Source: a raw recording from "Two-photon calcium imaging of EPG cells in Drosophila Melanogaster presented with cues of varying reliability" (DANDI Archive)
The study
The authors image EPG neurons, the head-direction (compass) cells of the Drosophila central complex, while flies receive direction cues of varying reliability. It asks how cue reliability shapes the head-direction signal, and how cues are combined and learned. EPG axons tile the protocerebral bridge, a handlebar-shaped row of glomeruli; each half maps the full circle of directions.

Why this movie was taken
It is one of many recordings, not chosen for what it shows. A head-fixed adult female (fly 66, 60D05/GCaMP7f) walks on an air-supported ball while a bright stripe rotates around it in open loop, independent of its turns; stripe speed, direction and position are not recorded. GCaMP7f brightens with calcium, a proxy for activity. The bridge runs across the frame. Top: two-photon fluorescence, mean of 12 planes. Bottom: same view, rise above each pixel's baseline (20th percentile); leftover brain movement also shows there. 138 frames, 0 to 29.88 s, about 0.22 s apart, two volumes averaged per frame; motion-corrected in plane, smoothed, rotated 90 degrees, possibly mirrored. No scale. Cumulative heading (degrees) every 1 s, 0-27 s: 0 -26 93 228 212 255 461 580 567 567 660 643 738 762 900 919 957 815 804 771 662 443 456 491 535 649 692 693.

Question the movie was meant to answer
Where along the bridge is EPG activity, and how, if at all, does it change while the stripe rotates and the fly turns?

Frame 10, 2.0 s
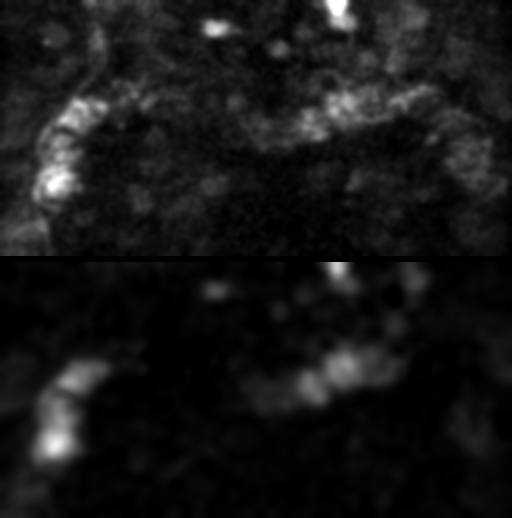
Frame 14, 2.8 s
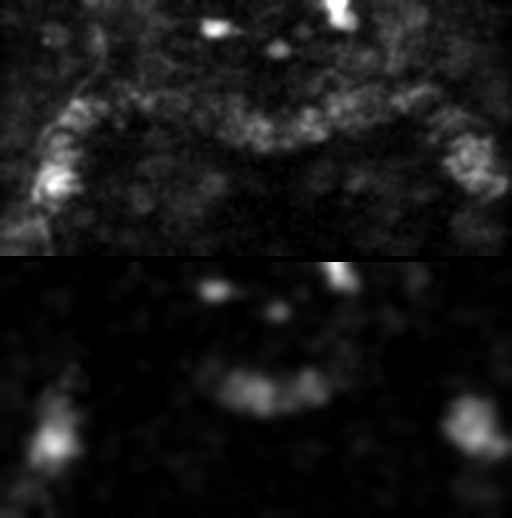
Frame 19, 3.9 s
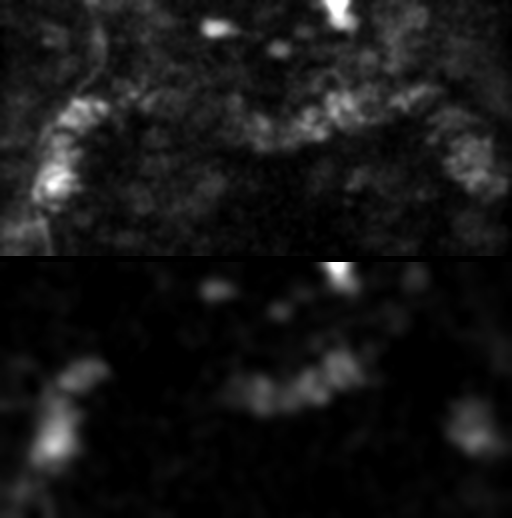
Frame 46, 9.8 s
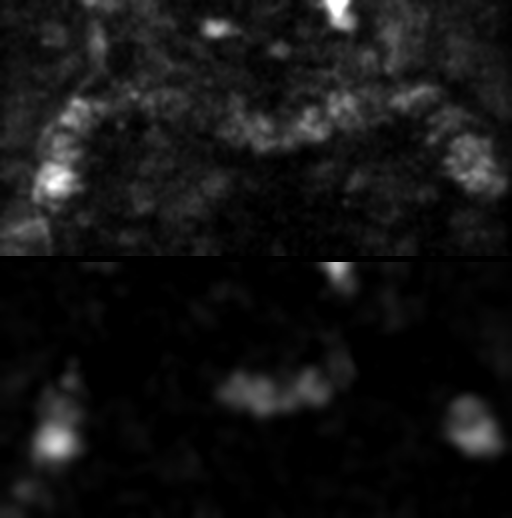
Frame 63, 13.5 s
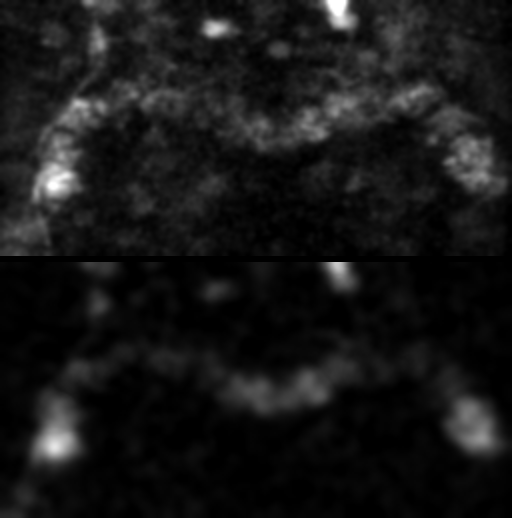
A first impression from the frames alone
The compass bump rocks out and back about every 3.8 s instead of circling or following the turns. Seen: both copies reach their far point near 1.3, 5.5, 9.2, 12.9, 16.6, 20.7, 24.6 and 28.1 s, then retreat, with no clearly resolved full circuit. The fly's listed heading accumulates 919 degrees by 15 s and later reverses. Known: a bump locked to a rotating cue, or integrating turns at full gain, should go round. Inference: the stripe probably paces the trips but captures the bump for only part of each lap, then it slips back, like an oscillator just outside its locking range. An internal rhythm, or turning evoked by the stripe, is less likely but not excluded.

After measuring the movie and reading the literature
Circling stripe rocks the fly's compass signal
While a bright stripe circled a fly, the activity marking her sense of direction swung out to roughly the same part of the map about every 3.8 seconds and back again, and in all seven swings that could be checked its return went opposite in sign to the turn she was making, though whether the turns cause the return is untested.

The fly's compass cells carry a bump of activity that marks direction, drawn twice along the bridge. Here a bright stripe circled the fly while she turned freely. The first reader saw the bump rock every 3.8 s.

Untested: stripe position is missing, so its phase is inferred, and the link to turning below was examined in this movie only, after seeing the traces.

The rhythm is real. The profile has a sharp 0.264-Hz peak (0 of 500 nulls as large), both copies agree and residual in-plane motion is about a tenth of a pixel. In the four of seven laps free of an ambiguous jump, the bump ended within 64 degrees of its start. Fly 64, at the same frequency, made whole turns in 4 of 7 laps.

The stripe very probably paces it. All five open-loop movies have a rhythm; fly 66 shows 0.26 Hz in one and 0.53 Hz in the other, near the 90 and 180-200 degrees per second among the source's stripe speeds.

Two details amend the first reading. The eight far positions lie in one band of about 96 degrees; five were reached from one side, three apparently from the other, but two of those three passed through a jump, so just one (20.6 s) is clear. And in 7 of 7 laps with heading, the return was opposite in sign to the simultaneous turn, including both laps with reversed turning. Turning speed was lap-locked here (p 0.004) but in none of the four other movies. The turn signs form only three runs, so this is fewer than seven independent tests.

Models give modest support. A windowed pull plus self-motion scores 0.317, better than with any of 24 shifted headings, but a uniform rotating pull reaches 0.358 with fewer parameters and gains nothing from heading; the best pulse fit has the opposite self-motion sign, and a regression saw no gain. Turning is not needed for rocking as such: in 15982100 the bump swings while heading changes little, though it is weakly defined there.

Averaging of planes cannot create the rhythm, but averaging two volumes may turn fast slides into apparent jumps, and depth motion was not corrected.

The nearest paper opened is the source, PMC12321575, which used this experiment for an extended figure I could not see; its readable text describes no rocking. Competition of visual and self-motion drive is known, so this is a new case of a known kind. Stripe and full-rate ball traces, separating turning from still laps, would settle it.

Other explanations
1. Uniform pull just outside its locking range (first reader's version), 0.3. For: simplest; error 0.358, close to the best. Against: needs a constant counter-drift of -0.8 rad/s; 20.6-s excursion approaches smoothly from the other side (1 of 8; two more ambiguous).
2. Stripe effective over only part of its path or through an uneven map, turning incidental, 0.15. For: rocking without much turning in 15982100. Against: windowed model without self-motion (0.356) is no better than uniform; pulse without it is 0.452.
3. Turning alone, evoked by the stripe, 0.03. For: 7 of 7 returns match. Against: heading-only model 0.586, near persistence; in 15982100, 12-19 s, listed heading stays within 39 deg while the bump swings roughly 100-150 deg, though vector strength is often only 0.2-0.4 there and swings fall to about 50 deg at 20-24 s.
4. Internal rhythm, 0.01. Against: one fly, two frequencies; three flies sharing two frequencies.
5. Brain motion or display artefact, 0.01. For: weak 0.25-Hz dx component. Against: 0.12 px, both copies move coherently.

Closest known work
Nearest opened: PMC12321575 (source paper). Same: dataset, open-loop stripe, competition of visual ring-neuron input and self-motion, bump sometimes following cue against turns. Left as new, in readable text only: lap-by-lap description of the rocking and its relation to turns in one recording. PMC5306390 (opened, passages): model of the bridge with rotating-bar input and competitors; simulation; no rocking in passages read. PMC5440168 (opened, keyword search, no open-loop match; abstract: turn-selective cells update the compass). PMC11446847 and PMC12724720 (opened, keyword search only): no rotating open-loop result found. PMC4704792, the original compass paper, could not be opened and may show related behaviour. PMC5529380, PMC10060160: abstracts only.

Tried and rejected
Regression of bump velocity on static and rotating cue terms: degenerate when the bump is locked, and heading added nothing beyond shifted headings. Heading-velocity spectrum showed no 0.26-Hz peak; unsigned turning speed did lock, chosen after the signed test failed. Unwrapped net rotation (-583 deg) rejected because of ambiguous jumps. First Nelder-Mead fits had not converged and were replaced by multistart fits. My first draft counted 2 opposite-side excursions; the table gives 3 of 8, only one unambiguous, and that claim is narrowed here. Not run, no calls left: turn-opposite return in other movies, held-out model test, closed-loop spectrum.

